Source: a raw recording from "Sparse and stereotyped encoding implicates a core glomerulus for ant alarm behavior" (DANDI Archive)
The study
The authors image odour-evoked calcium signals in the antennal lobe, the brain's first smell centre, of living clonal raider ants (Ooceraea biroi). They ask how alarm pheromones are represented across glomeruli, and how alike this is between individuals.

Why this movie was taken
It is one of many recordings of several ants given alarm pheromones, general odorants or paraffin oil (negative control); it was not chosen for what it shows and may be uneventful. A worker 91-98 days into adulthood (ObirOrco-QF2, 15xQUAS-GCaMP6s, ie1-DsRed) received 3% 4-methyl-3-heptanone, an alarm pheromone, from 2.3 to 7.3 s. GCaMP6s in olfactory sensory neuron axons brightens as calcium rises. Right antennal lobe, two-photon; up is lateral, right is anterior, though the picture may be rotated or mirrored. Left: fluorescence, dim planes brightened. Right: largest dF/F among planes against the first two volumes, black 0% or less, white +150%; falls are not shown, and movement or depth drift can cause speckle, patches or bright edges. Maximum projection of 8 of 33 planes (35-140 µm deep, 15 µm apart), so depth is lost; sideways movement corrected per plane. 40 frames, about 1.2 s apart, 0-47.18 s; 0.385 µm per pixel.

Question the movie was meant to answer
Does fluorescence in the antennal lobe change around the odour stimulus, and if so where, when and for how long?

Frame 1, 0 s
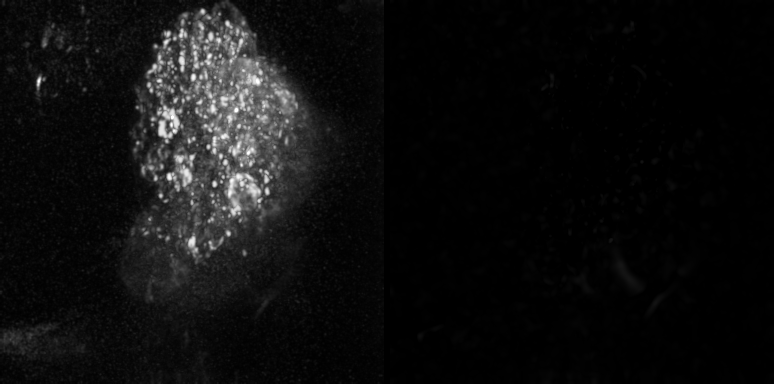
The axon terminals of olfactory sensory neurons fill this worker's antennal lobe, where they synapse in round glomeruli onto projection neurons and local interneurons. Each neuron's soma lies in the antenna; Orco, the co-receptor that pairs with a tuning odorant receptor, marks the population expressing GCaMP6s here. In insects generally, neurons sharing a receptor converge on the same glomerulus, so an odour becomes a spatial pattern of activity; clonal raider ants have roughly 500 glomeruli. When odour opens the receptor channels, spikes travel to the terminals and voltage-gated calcium entry brightens GCaMP6s. The experiment asks which glomeruli 4-methyl-3-heptanone recruits, and for how long, once it arrives at 2.3 s.

The lobe is now at its pre-odour baseline. Resting GCaMP6s fluorescence shows the innervated neuropil as a compact mass, with a few rounded, brighter clusters that are probably individual glomeruli, and a dimmer region beside it. The dense bright puncta may be axonal swellings or accumulated reporter in this old worker; their brightness reflects indicator amount as well as calcium, so it is not evidence of activity. The nearly black dF/F map shows no focal rise, but this volume is part of its own reference, so it says little about spontaneous firing.

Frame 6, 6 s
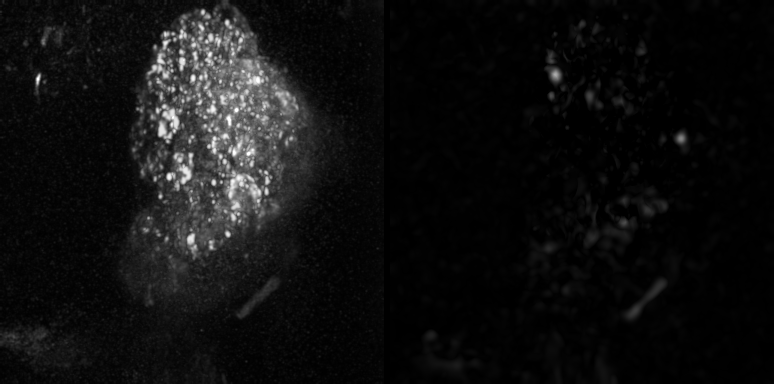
Two small sites in the lobe rise late in the odour pulse, but each is only 3 to 4 µm wide, more like a single bright axonal punctum than a whole glomerulus. One lies on the posterior-lateral margin and builds over 5 to 6 s; the other, near the anterior edge, is faint at 5 s and stands out at 6 s. If they are responses, sensory neurons sharing a tuned receptor are firing and calcium is entering part of their terminal field. Odour delivery and GCaMP6s rise time could account for the lag after 2.3 s: in another recording of this ant, a second alarm odour given at the same time also lit a glomerulus, about 11 µm wide, only from about 6 s.

Most of the lobe shows no comparable rise, so any recruitment is sparse so far. A rod-like structure outside the lobe shows in every second volume and a differently angled limb tends to replace it in between, a rhythm already present before the odour. The brain is therefore moving in depth regardless of the pheromone, perhaps with haemolymph pumping or ventilation. Movement could also feed the marginal spot, which sits on a bright edge; persistence would argue against that.

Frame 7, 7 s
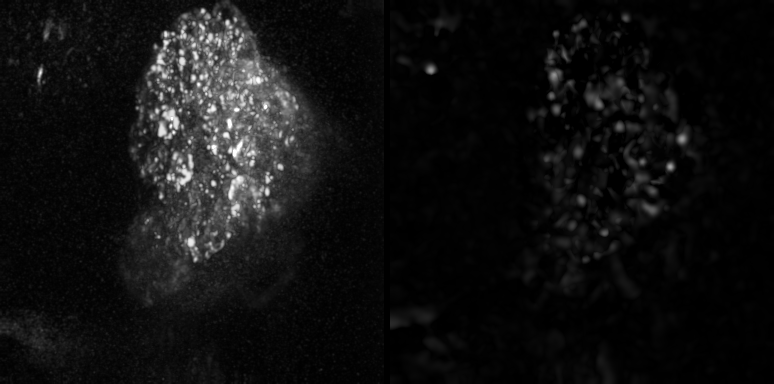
The ant's brain has probably shifted in depth and not simply with its earlier rhythm, so this volume reveals more about tissue movement than about odour coding. Small dF/F rises now speckle nearly the whole lobe as dots and curved slivers, covering about a tenth of it against 2% in the last volume. The bright puncta change their pattern at the same time, and a spot lights up in tissue well outside the lobe. Firing sensory axons would not explain all of these together; muscle contraction or haemolymph pulsation moving the brain could. The rod's absence adds little, because it has come and gone in alternate volumes since before the odour. Lobe-wide speckle also steps up at 6 to 8 s in two other alarm-odour recordings of this ant, so the shift may be linked to the odour or the change in airflow, but that is a guess.

Against this background, the anterior site holds its position for a second volume, now with a similar spot nearby, so it remains a weak candidate for a tuned glomerulus. The posterior-lateral site has faded by about a quarter as the pulse is just ending. Widespread recruitment of glomeruli is not supported; a real response should outlast the shift.

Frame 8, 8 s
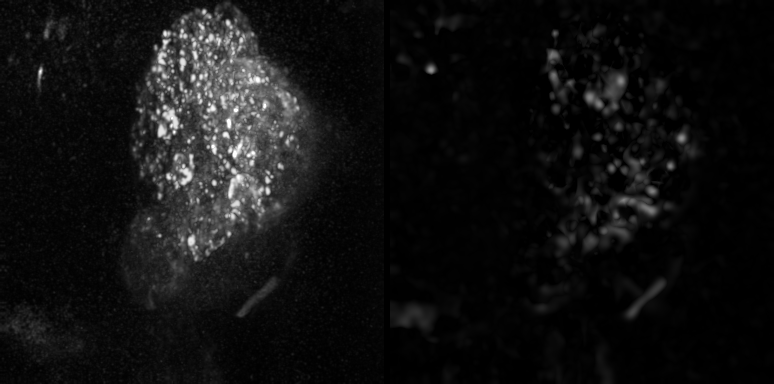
A better candidate for an odour response is emerging in the lateral half of the lobe, just after the pheromone pulse ended at 7.3 s. A smooth, rounded patch, about the size expected of a glomerulus, was only a faint haze in the last volume and is now about twice as bright, with compact spots beside it. A filled patch is what calcium entering many terminals of one sensory neuron type would produce, whereas displaced puncta tend to leave dots and slivers. Its timing is reasonable: in another recording of this ant, a glomerulus answering a second alarm odour was also still brightening at 7 to 8 s.

The brain still appears displaced. The rod has returned in its usual alternation, yet the speckle across the lobe has not cleared, and curved slivers have strengthened along the medial-anterior part. The two anterior spots persist, but so does the spot outside the lobe, so persistence alone is weak evidence of firing. The new patch needs to rise and decay smoothly to be convincing.

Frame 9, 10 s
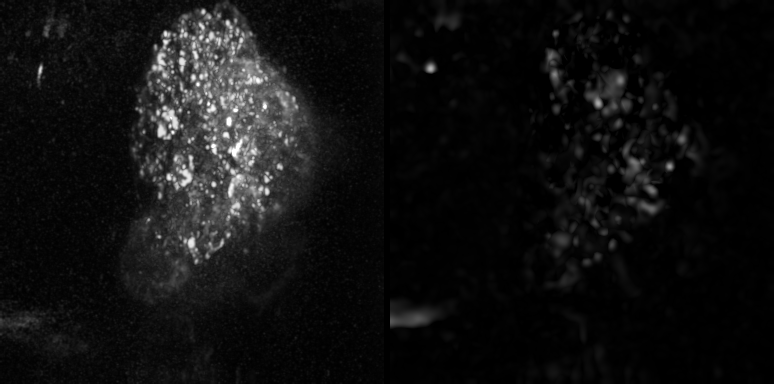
The lateral patch, the best candidate for a pheromone-tuned glomerulus, holds its place and roughly its brightness about 2 s after the odour ended, while much of the lobe around it changes. If sensory terminals there are responding, calcium has reached a plateau rather than begun a clear decay. Lingering odour, continued receptor firing and slow GCaMP6s decay could each sustain it.

The brain is still moving: the rod beside the lobe has gone again, a streak in tissue beyond the lobe has strengthened, and the medial-anterior slivers have broken up or rearranged. That turnover within one volume fits displaced bright puncta better than glomerular firing. The patch's smooth shape survives this change, which modestly favours calcium, although a lasting depth offset could also hold it. One anterior spot has dimmed and its neighbour remains bright, but the spot outside the lobe persists too, so neither is convincing. Any recruitment still looks sparse.

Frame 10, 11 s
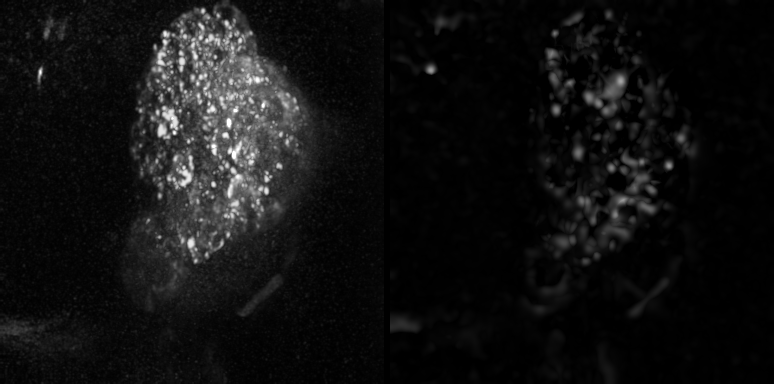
The lateral patch still looks like the best candidate for a pheromone-tuned glomerulus. After dipping by about a fifth at 10 s, its body is now more than half as bright again, about 4 s after the odour ended, so my "plateau" at 10 s was premature. If the sensory terminals there are responding, calcium is still high or climbing. Such timing is plausible: in another recording of this ant, a glomerulus answering a second alarm odour stayed near its maximum until about 13 s, through lingering odour, continued receptor firing or slow GCaMP6s decay.

Tissue movement remains a serious alternative. The rod has returned, as it had when the patch first brightened at 8 s, but it does so every second volume, so this match is weak evidence by itself. The medial slivers follow it more clearly, bright at 8 and 11 s and dimmer between, as tissue moving in and out of the imaged planes would be. The compact neighbours have traded brightness, as displaced puncta would. Broad recruitment is still unsupported.

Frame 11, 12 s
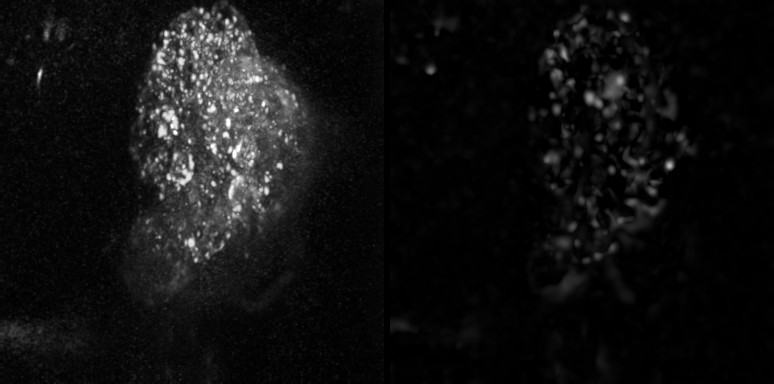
The lateral patch, still the best candidate for a pheromone-tuned glomerulus, stays raised about 5 s after the odour ended. Its body is less than a tenth dimmer than in the last volume, so terminal calcium, if that is the source, is near its height rather than clearly falling. The rod has almost vanished again, in its usual alternation, yet the patch keeps nearly all of the rise it made when the rod returned at 11 s. The medial slivers do not: one that flared with the rod has almost gone. The patch is therefore less tied to this depth rhythm than they are, although a slower displacement could still hold it bright.

The larger of the paired compact spots beside the patch has brightened again while its partner held, so they do not track the patch exactly. Broad curved bands have appeared along the anterior and medial-anterior margins, where a displaced lobe edge would produce them. One anterior spot has brightened while the one outside the lobe dimmed, which slightly helps its case, but one volume of divergence is weak evidence.

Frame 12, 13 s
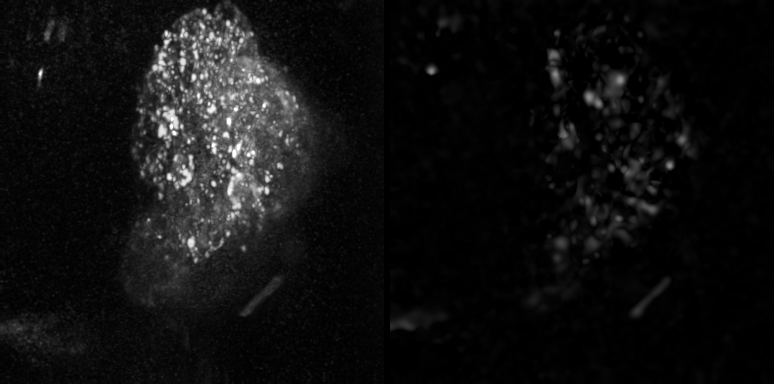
The sensory terminals behind the lateral patch may now be losing calcium, about 6 s after the odour ended. The patch's diffuse body has dimmed by about a third although the rod is fully back, so its brightness does not follow the depth rhythm the rod reports. A decline as receptor firing wanes would fit, though a step this large in 1.2 s is quick for GCaMP6s. The compact spot within the patch and the neighbouring pair have barely changed. They may be displaced puncta, or terminals that clear calcium more slowly.

A second area is beginning to brighten in the posterior lobe, over a bright cluster: a pointed streak with a fainter patch beside it, hinted at in the last volume. It could be one or two glomeruli starting to fire, but its hard edges suggest bright terminals sliding into the imaged planes. The curved band at the anterior edge has broken up, as a shifting lobe border would. The anterior spot has lost about a quarter of its brightness and the one outside the lobe has hardly changed, so their divergence has shrunk without showing which is neural.

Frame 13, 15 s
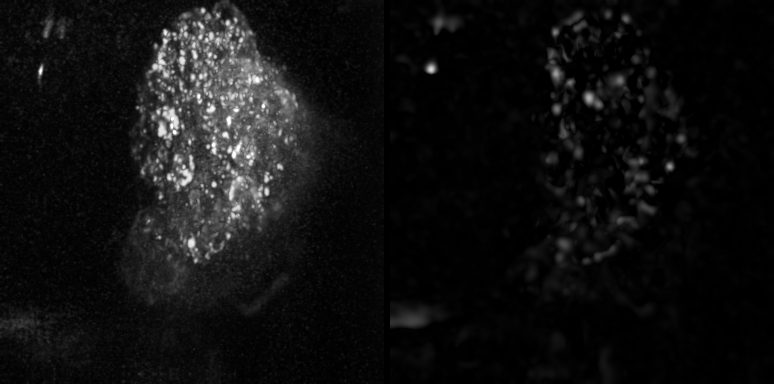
The lateral patch now dims too fast to be read as simple calcium clearance from sensory terminals, about 7.5 s after the odour ended. Its diffuse body loses more than half its brightness in one volume, leaving about a quarter of the 11 s level, and the compact spot within it dims as well. In another recording of this ant, a glomerulus excited by a second alarm odour took roughly 15 s to fall by half, so terminals and GCaMP6s here can be much slower. A waning response may contribute, but movement of the tissue probably adds to this loss, even though the patch did not follow the rod.

The neighbouring pair has instead brightened slightly. These could be terminals of a different sensory neuron type that stay active longer, but the spot outside the lobe has doubled, so displaced puncta are at least as likely. The faint posterior patch holds in place. Fresh dots along the lateral and posterior edges and a curved sliver at the medial edge fit continuing brain movement, not new recruitment.

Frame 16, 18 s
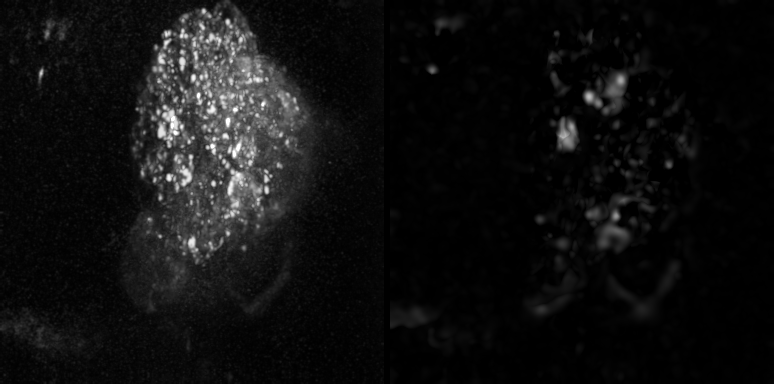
The sensory terminals may be firing in a new burst in several glomeruli about 11 s after the odour ended, but a large brain displacement could produce the same picture. The posterior patch, present at less than half this strength since 13 s, doubles or more in one volume and fills out beside its bright cluster; rounded areas rise medially; and the lateral patch brightens again. Filled areas stand out while many of the scattered dots and slivers weaken, which favours calcium entry. If real, such late activity could reflect a fresh encounter with lingering pheromone or spontaneous firing.

Against that, a full V-shaped structure appears at the same moment outside the medial edge, joining the rod's position to the other limb, so the tissue has clearly moved. The medial area also glowed at 8 and 11 s, both times when the rod was in view. The posterior patch has sharp internal edges, as displaced bright terminals would.

The lateral patch had tripled at 16 s, dimmed at 17 s and more than doubled now. A glomerulus filling and clearing with calcium would hardly swing this fast with this indicator. The neighbouring pair stays bright while the spot outside the lobe fades, slightly favouring a local source for the pair.

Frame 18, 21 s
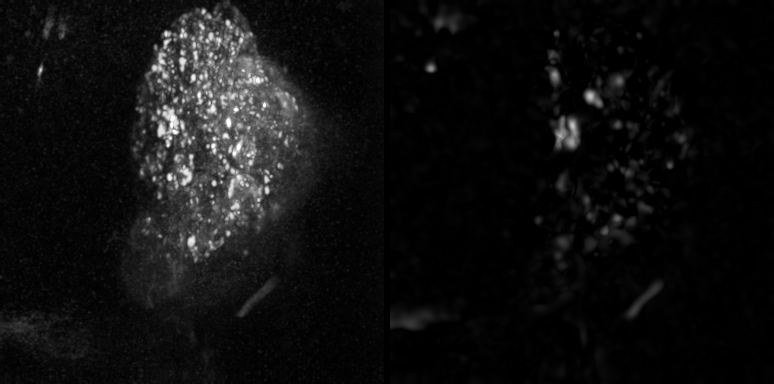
The tissue is probably shifting back in depth, which weakens the 18 s idea of a new burst in several glomeruli. The medial rounded areas and the lateral patch held through 19 s, then dimmed sharply within one volume, the patch to about a third, as the V outside the lobe collapsed back to the single rod. Sensory terminals could stop firing together, but GCaMP6s releases calcium slowly, so an abrupt shared loss, in step with non-neural tissue, fits movement better. The lateral patch, still faintly present, is therefore a less secure pheromone response.

The posterior patch behaves differently: it stays bright about 13 s after the odour ended, dimming by no more than a fifth. Persistence through the shift could mean sustained calcium in one or two glomeruli, but the patch keeps the two hard-edged lobes it had at 18 s over a bright cluster, as displaced terminals would. A posterior-lateral marginal spot has brightened, and the compact pair holds. The spot outside the lobe also persists, so neither shows firing on its own.

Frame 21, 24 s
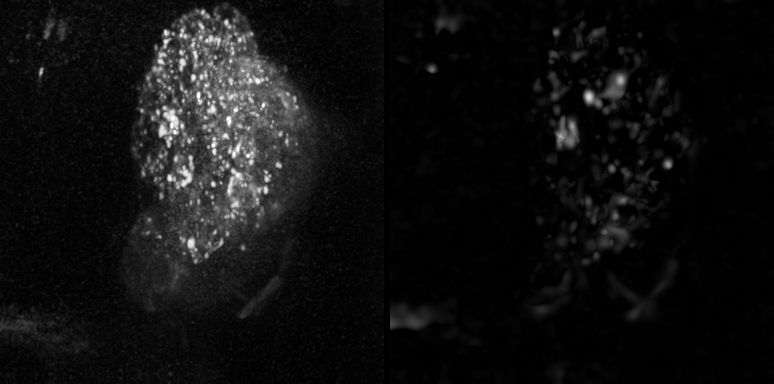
The lateral patch now behaves more like tissue moving in and out of the imaged planes than like a lasting response to the pheromone. It nearly vanished at 22 s as the rod disappeared, then refilled within one volume at 23 s as the rod returned, and it holds at 24 s with the V reappearing. The match is imperfect, because the patch was dim at 21 s while the rod was bright. A fresh burst in one sensory neuron type, about 16 s after the odour, therefore remains possible, and the patch's smooth body is compatible with one.

The posterior patch is dimming slightly, with its internal pattern unchanged through these shifts. Slow calcium clearance from terminals could do that, but so could a lasting offset of the bright cluster beneath it. The posterior-lateral marginal spot has broken up, as displaced puncta would, while the larger spot of the compact pair holds. The anterior spot has brightened, but speckle has spread across the lobe too, so broad recruitment remains unsupported.

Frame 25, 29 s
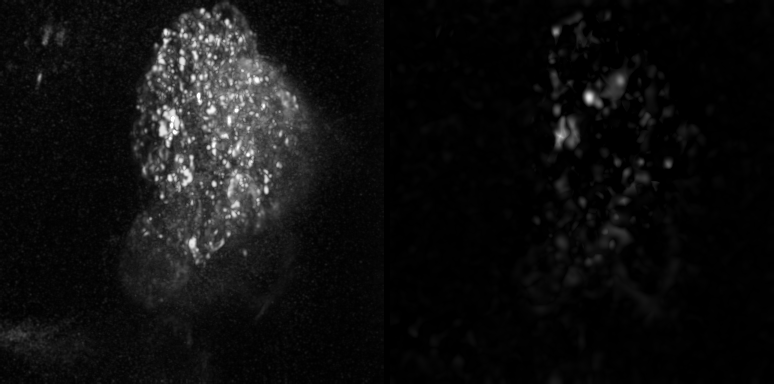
The medial part of the lobe was probably carried into the imaged planes again rather than excited by leftover pheromone. Two adjoining medial areas began to brighten at 24 s, were strongest at 25 and 27 s, then fell to less than half by 29 s. They occupy about the same place as the medial rise at 18-19 s, and both episodes came while the V outside the lobe was visible. They form arcs around a dark gap, as displaced glomerular borders would. The match is loose, since the V outlasted their peak, so a repeated burst in the same sensory neuron type remains possible.

The lateral patch stepped down by about 40% at 25 s and has held there since, even though the rod has now almost gone. That again shows that its brightness is not set by the rod's depth alone. Along with the posterior patch and the compact pair, it stays raised about 22 s after the odour ended. Sustained terminal calcium could explain this, but a lasting offset in tissue position remains just as plausible. The larger spot of the pair is still gaining brightness, which fits a bright structure drifting slowly into the imaged planes better than a response to a pulse long over.

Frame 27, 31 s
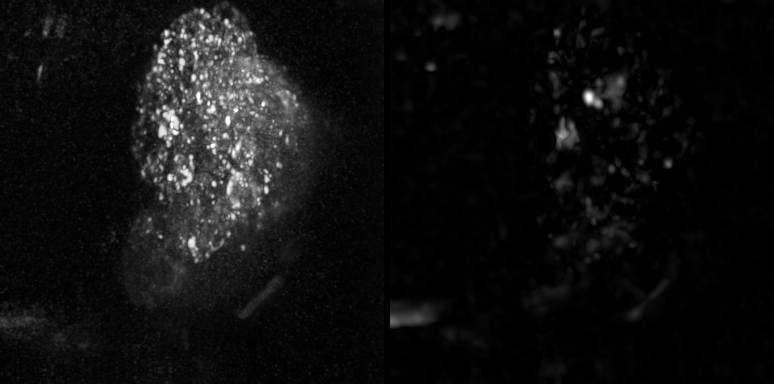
The whole lobe was probably carried briefly out of its imaged depth and back, and this governs the lateral patch more than odour-driven firing does. At 30 s the patch vanished while dF/F rose in a broken ring along the lobe's lateral, anterior and posterior margins, leaving much of the interior dark. One volume later the ring was gone and the patch had returned, its body at least as bright as at 29 s and its compact spot a little fainter. Calcium clearance and GCaMP6s unbinding would hardly erase and restore one patch this quickly, whereas a lobe with a changed optical cross-section would brighten at its rim. The rod and a band of tissue beyond the posterior-medial side brightened at 31 s, so non-neural structures moved too. Movement therefore clearly controls whether the patch is seen, although it could be masking a sustained calcium signal.

The compact pair stayed bright throughout and the posterior patch largely held, though its anterior lobe dipped at 30 s. They are less sensitive to this movement, but persistence 24 s after the odour still fits lasting displacement as well as calcium.

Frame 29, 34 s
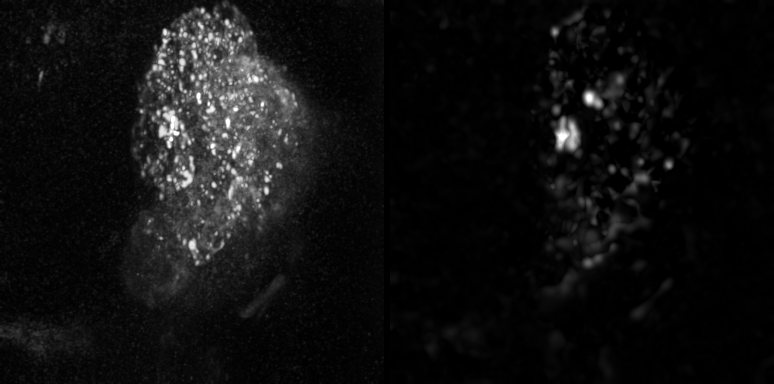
The sensory terminals of one posterior glomerulus may be taking up calcium again, about 27 s after the odour ended. The posterior patch brightens in two steps, at 33 and 34 s, keeping its two lobes and dark cleft, and the cluster beneath it also looks brighter in the fluorescence. A graded rise in a fixed shape suits renewed firing of one sensory neuron type, and it does not follow the V, which appears at 33 s and is replaced by the rod at 34 s. Because it comes so late, spontaneous firing is at least as likely as leftover pheromone, and a slow depth drift of this bright cluster remains possible.

The lateral patch instead held at 33 s and dimmed at 34 s, so the two patches do not share one signal. As it dims, the tissue band beyond the lobe and the spot outside it nearly vanish, which again fits movement. The compact pair outlasts that outside spot, modestly favouring a separate source.

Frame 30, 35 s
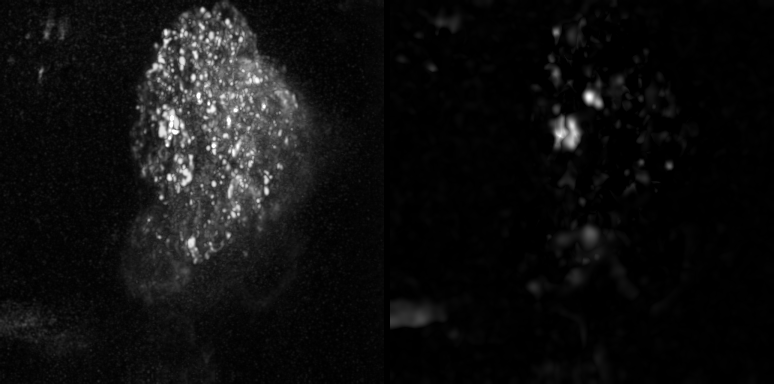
The brain has shifted in depth again, and the posterior glomerulus shows no further calcium rise through that shift. The rod disappears, the tissue band beyond the posterior-medial side lights up, and much of the speckle in the anterior and medial lobe fades within one volume, which is too coordinated with non-neural tissue to be sensory neurons falling silent.

The posterior patch stays bright, but its two lobes diverge: the posterior one loses its brightest core while the anterior one fills out. Terminals of one sensory neuron type would be expected to change more uniformly, so this weakens the "fixed shape" argument for renewed firing I made at 34 s and favours displaced bright terminals, though a sustained calcium signal could lie beneath.

The compact pair barely changes, so it is the signal least sensitive to this movement. A soft, rounded medial area appears as the tissue moves, so it is probably shifted neuropil rather than a newly recruited glomerulus.

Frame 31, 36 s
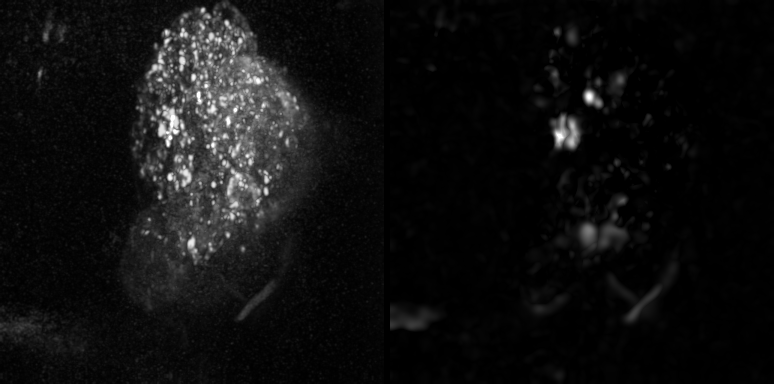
Part of the medial lobe has probably been carried into the imaged planes again, rather than excited about 29 s after the pheromone ended, but a second site there is new. The anterior medial area that was bright at 18-19 and 25-27 s fills in once more as the rod returns and the V outside the lobe reforms, which ties it to depth. The soft rounded area just posterior to it, across a dark cleft, has grown for a third volume. It barely rose in those earlier episodes, although the V was just as visible, and this time it began before the V. Spontaneous or late firing in one glomerulus's sensory neurons is therefore possible there, though so is neuropil reached by a larger or different shift.

The lateral patch refills only faintly as the rod returns, again more like shifting depth than a fresh response. In the posterior patch, the posterior lobe regains its bright core as the anterior lobe dims, reversing the last step. Calcium in one set of terminals would hardly trade places this way, which supports displaced bright terminals. The larger spot of the compact pair barely changes.

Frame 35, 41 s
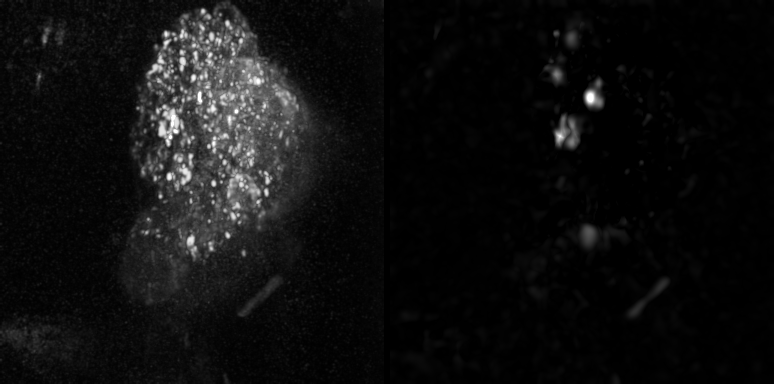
The posterior glomerulus may now be losing calcium as its sensory neurons fire less, about 34 s after the odour ended. After 38 s both lobes of its patch dim together over several volumes, keeping their cleft and bright core. That fits calcium clearance from terminals better than the trading of brightness I stressed at 36 s, but slow depth drift of the bright cluster could look the same. Drift is likely: the speckle has thinned and the lobe's punctate pattern has moved partway back toward how it looked before the odour.

The medial areas separate. The V outside the lobe persists to 40 s, and when only the rod remains at 41 s the anterior area nearly vanishes, as shifted tissue would. The rounded area dims too but survives. Having also preceded the V, it is less fully explained by this displacement, so spontaneous or late firing there remains possible.

The larger spot of the compact pair has stopped brightening and levels off at the top of the display range, while the lateral patch fades to nothing. The spot's climb began during the odour pulse and took about 30 s, and in the fluorescence it is one bright punctum 4 to 5 µm long. Such a slow rise suits a structure drifting into an imaged plane better than calcium following a 5 s pulse.

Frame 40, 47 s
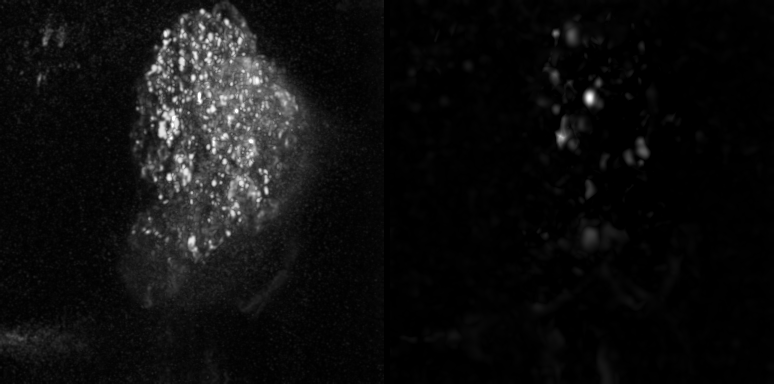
The anterior half of the lobe ends the recording with a small late rise, probably displaced terminals but possibly spontaneous firing. A faint spot at 44 s becomes two adjoining ones by 46 s and holds at 47 s, where the fluorescence also shows a brighter cluster. A medial sliver appears at 45 s and then fades. Non-neural tissue moves meanwhile: the rod gives way to the other limb of the V, and the band beyond the posterior-medial side brightens, then fades. Almost 40 s after odour offset, a direct pheromone response is unlikely.

The posterior patch's anterior lobe fades far more than its posterior lobe, which weakens the shared calcium clearance I suggested at 41 s. In the compact pair, the smaller spot fades while the larger stays bright. The rounded medial area persists for several volumes without the V, so that displacement alone does not explain it.

Overall, this ant shows no broad recruitment of glomeruli. A sparse response, perhaps the lateral patch from 7-8 s, remains possible but cannot be separated from brain movement, and a repeat of the same pheromone in this ant did not light a matching patch.

